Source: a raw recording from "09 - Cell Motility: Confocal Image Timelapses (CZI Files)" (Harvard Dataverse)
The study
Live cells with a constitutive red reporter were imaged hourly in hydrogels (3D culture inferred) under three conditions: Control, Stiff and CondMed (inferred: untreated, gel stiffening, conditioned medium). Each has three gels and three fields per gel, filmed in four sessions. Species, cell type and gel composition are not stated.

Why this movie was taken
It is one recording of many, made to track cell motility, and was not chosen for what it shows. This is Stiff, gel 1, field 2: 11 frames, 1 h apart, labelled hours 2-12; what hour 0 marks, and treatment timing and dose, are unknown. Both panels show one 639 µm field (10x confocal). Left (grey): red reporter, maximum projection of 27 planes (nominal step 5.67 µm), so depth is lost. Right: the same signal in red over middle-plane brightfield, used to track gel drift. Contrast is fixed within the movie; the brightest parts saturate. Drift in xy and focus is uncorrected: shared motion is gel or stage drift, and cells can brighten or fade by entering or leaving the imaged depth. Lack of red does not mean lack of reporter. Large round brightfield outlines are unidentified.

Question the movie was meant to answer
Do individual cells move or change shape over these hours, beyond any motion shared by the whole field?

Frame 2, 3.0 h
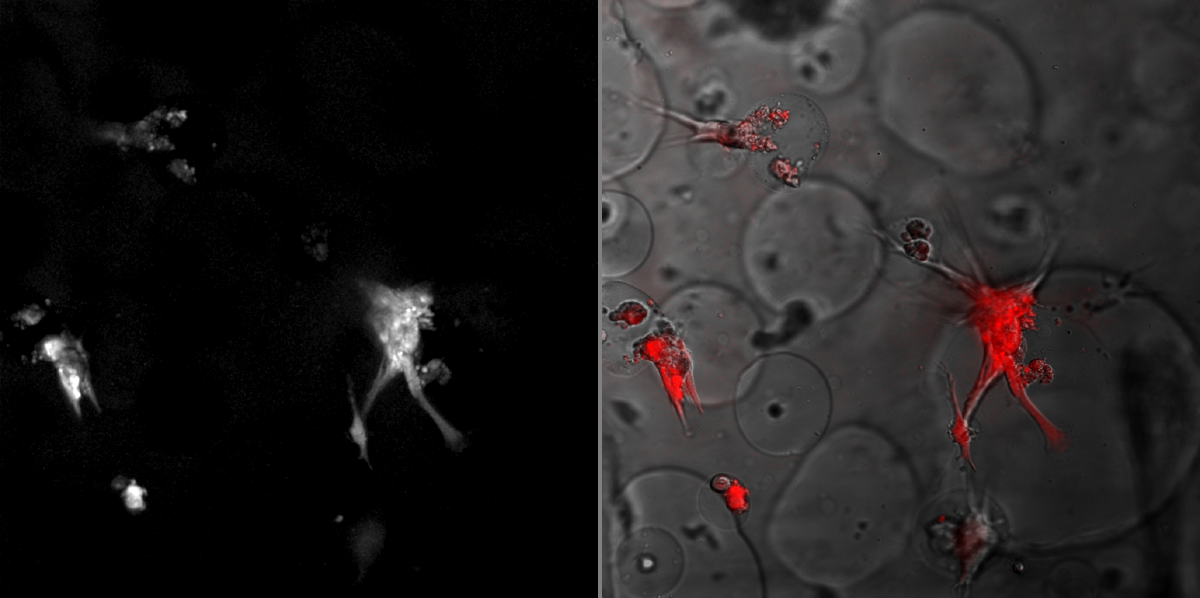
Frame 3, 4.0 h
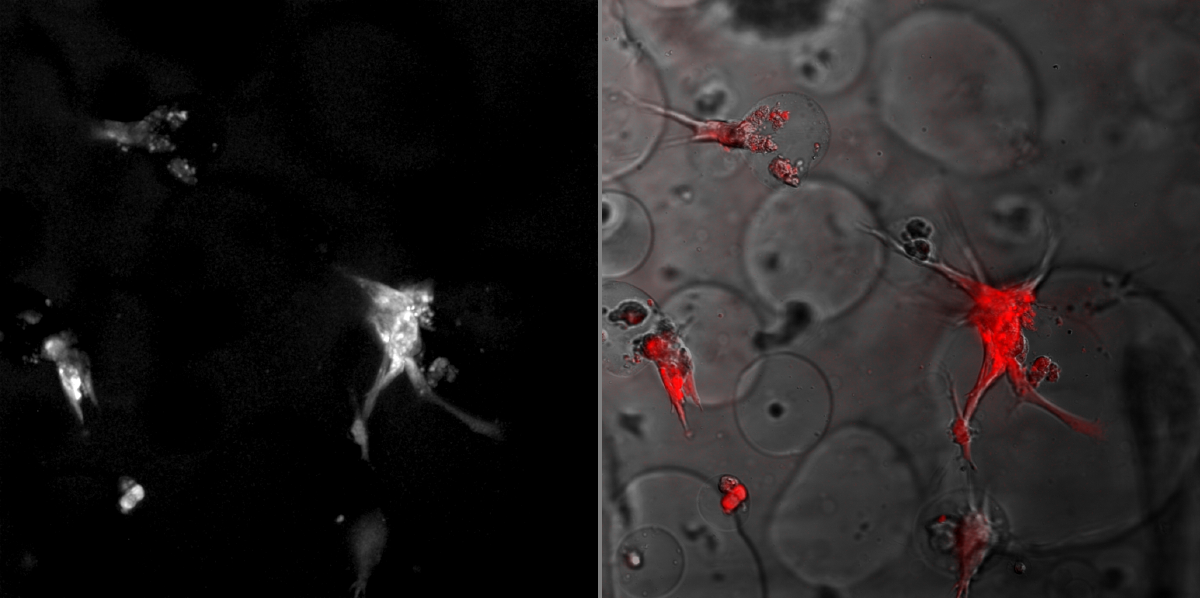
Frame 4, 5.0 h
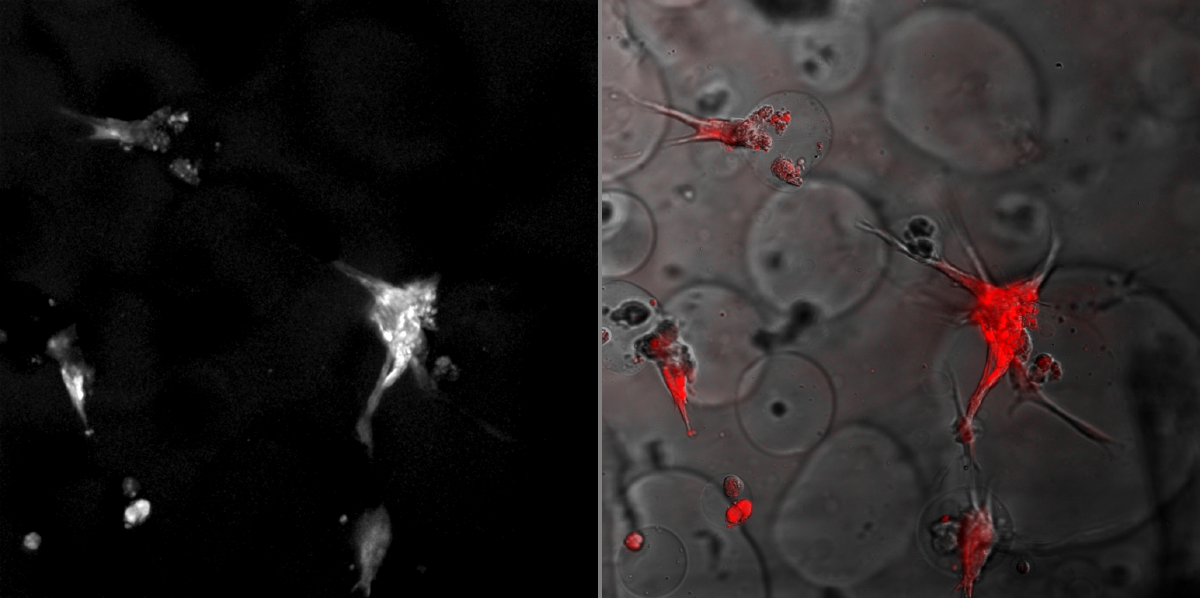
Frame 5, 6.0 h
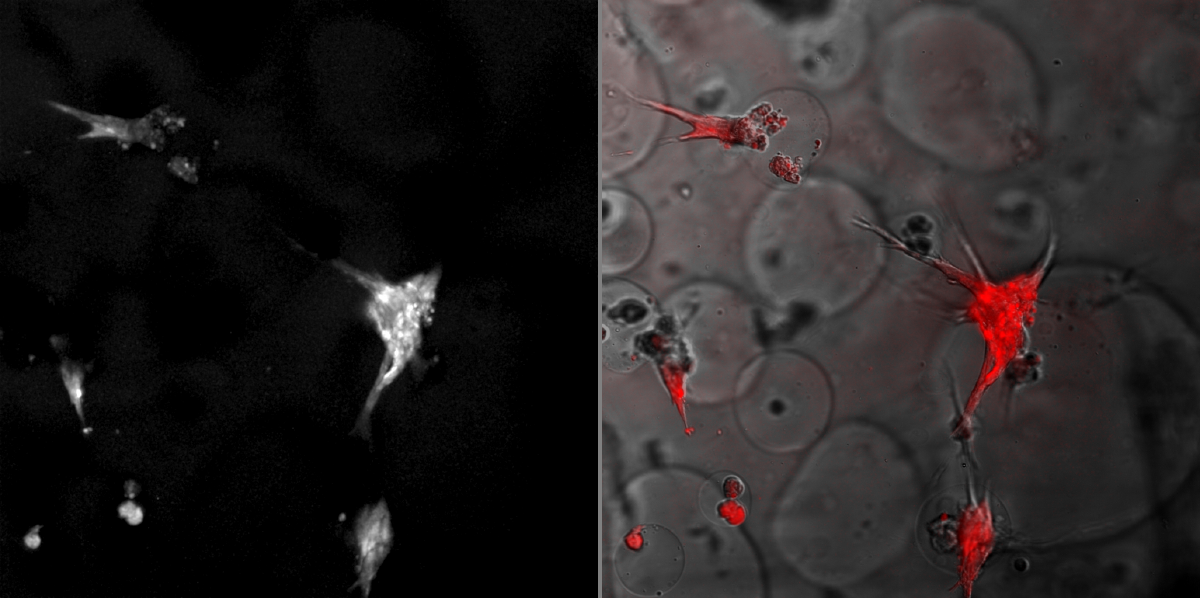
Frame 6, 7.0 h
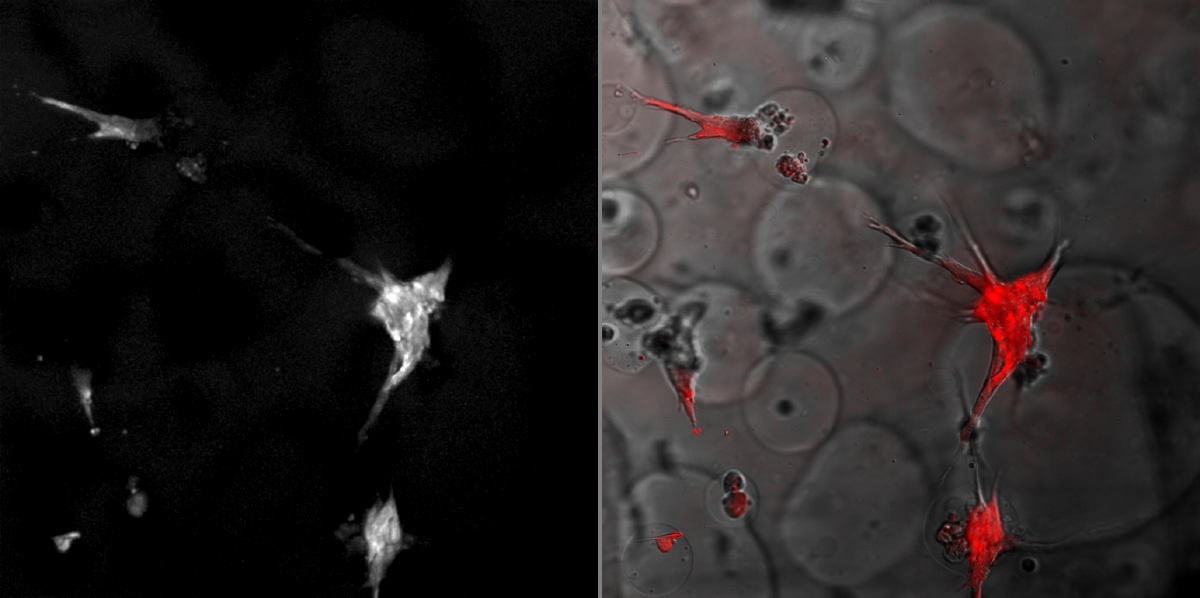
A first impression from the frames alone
A cell goes dark while still sharp in brightfield, which focus drift does not easily explain. Seen: the round body carries reporter at 2-3 h, less at 4 h and almost none at 5-6 h, yet its rim stays crisp in brightfield at 5 h. The adjoining lumpy base loses most of its reporter by 6 h, also before its strongest blur, while the taper stays labelled. Background: the projection spans about 147 µm around the brightfield plane, so a body sharp in that plane should lie well inside the imaged depth. Inference: reporter may really be lost, by leakage through a failing membrane or by quenching or degradation in a dying cell. This weakens the summary's view that focus drift explains most dimming. An offset between the brightfield and fluorescence planes remains possible.

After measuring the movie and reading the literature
Cell probably fades by drifting out of depth
A rounded cell and its neighbour lose their red label as they go out of focus, in a sweep shared by most of the field, so slow drift of the gel out of the imaged layer is a likelier cause than the cell losing its label by dying.

The test that would decide this, red signal against depth in the raw stack, cannot be run here. The movie keeps only a maximum projection, which removes depth, and beside it a single brightfield plane. That treatment could by itself make a cell leaving the stack look like a cell losing its label.

The fading is real. After tracking, the round body's red falls from 19.8 at 2 h to 0.1 at 5 h, and the neighbour's lumpy base from 82.6 to 2.5 by 6 h. The claim that the body stays sharp is half right. Its rim keeps about three quarters of its steepness at 5 h, but its fine texture falls every hour from the start, in step with the red (r = 0.89), and its granular interior is gone by 5 h.

The first reader was also right that red goes before the blur is strongest. But so it does in 11 of 13 regions of this movie, including arms of extended cells. It is a property of the recording, not of one dying cell. It suggests that the useful depth is thinner than 147 µm or set off from the brightfield plane; this is inference.

Drift is favoured for three reasons. In 13 of 15 regions red follows sharpness at 0.80 or better, and the bottom cell shows the reverse, gaining both. In one tapered cell the loss sweeps from base to tip over about 5 h while the tip gains label. Other cells lose some parts as others enter.

Several results go against a pure focus account. The tip and the top-left arm do not follow sharpness, and a lower-left pair dims abruptly with little blur. In Stiff Gel2 Image3, 3 of 12 objects vanish with falling sharpness and 4 appear, but one pair dims to 0.21 without a matching fall. In CondMed Gel3 Image1 one cell dims to 0.32 while still crisp. So some dimming has another cause, perhaps bleaching or change of shape; this was not tested. In the four movies that look steady by eye, none of 19 objects falls below 0.32.

I put drift at about 88% as the main cause and death-related loss at about 7%. The record already warns of uncorrected focus drift, no paper by the authors was found, and both axial drift and loss of labelled cells on death are known. Nothing new remains.

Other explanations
1. Reporter lost by leakage, quenching or degradation in a dying cell: about 7% as the main cause. For: the body is round and lumpy, its red falls about 99% by 5 h while texture falls about half and rim steepness a quarter, and points (c)-(e) show dimming that sharpness does not account for. Against: the early loss of red is shared by 11 of 13 regions, extended cells included, and the neighbour's loss is a sweep with gain at its tip. No death dye was used, so it is untested for the body.
2. Thin or offset effective stack: part of the drift explanation rather than a rival; about 70% likely, untested.
3. Photobleaching as the main cause: about 2%. Against: the bottom cell and big upper cell brighten in the same hours. It may add to the dimming in (e).
4. Laser, gain or display change: about 2%. Background haze rises to 9 h and drops at 10 h, so a frame-wide change exists, but it cannot give losses and gains side by side at 4-6 h. Clipping near black may exaggerate the final fall to zero.
5. The body rolling or climbing within its droplet: about 1%; it would look the same in projection.

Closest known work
PMC10022679 (Fast4DReg; passages opened). Same: lateral and axial drift is a common problem in live 3D fluorescence movies and can prevent accurate quantification. Differs: it corrects drift computationally and does not describe label loss in hydrogel cells.
PMC9449453 (passages opened). Same: labelled cells round up and labelled neurons finally disappear as they die; nuclear mApple leaks out of the nucleus. Differs: mouse neurons with a death biosensor.
PMC5943362 (search result only): focus control in long yeast time-lapses.
Left as new: nothing; both drift and death-related loss of label are known.

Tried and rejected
Whole-field sharpness: too coarse, since it stays near 1 (1.05) even in the movie with clear vanishing. Correlation across objects of red change with sharpness change: weak here (0.44, n = 10), not relied on. Red-sharpness correlation in the other movies: mixed, from -0.83 to 0.98, so it is used as evidence only in this movie. Rim steepness as the only focus measure: it falls more slowly than texture and gives the first reader partial support. The sharpness index is unreliable in empty gel and at the tiny tip. Correlation between two falling curves is weak evidence alone, so hourly changes were also tested; these fail in the lower taper (0.00), tip (-0.12), top-left arm (0.03) and lower-left pair (-0.26).

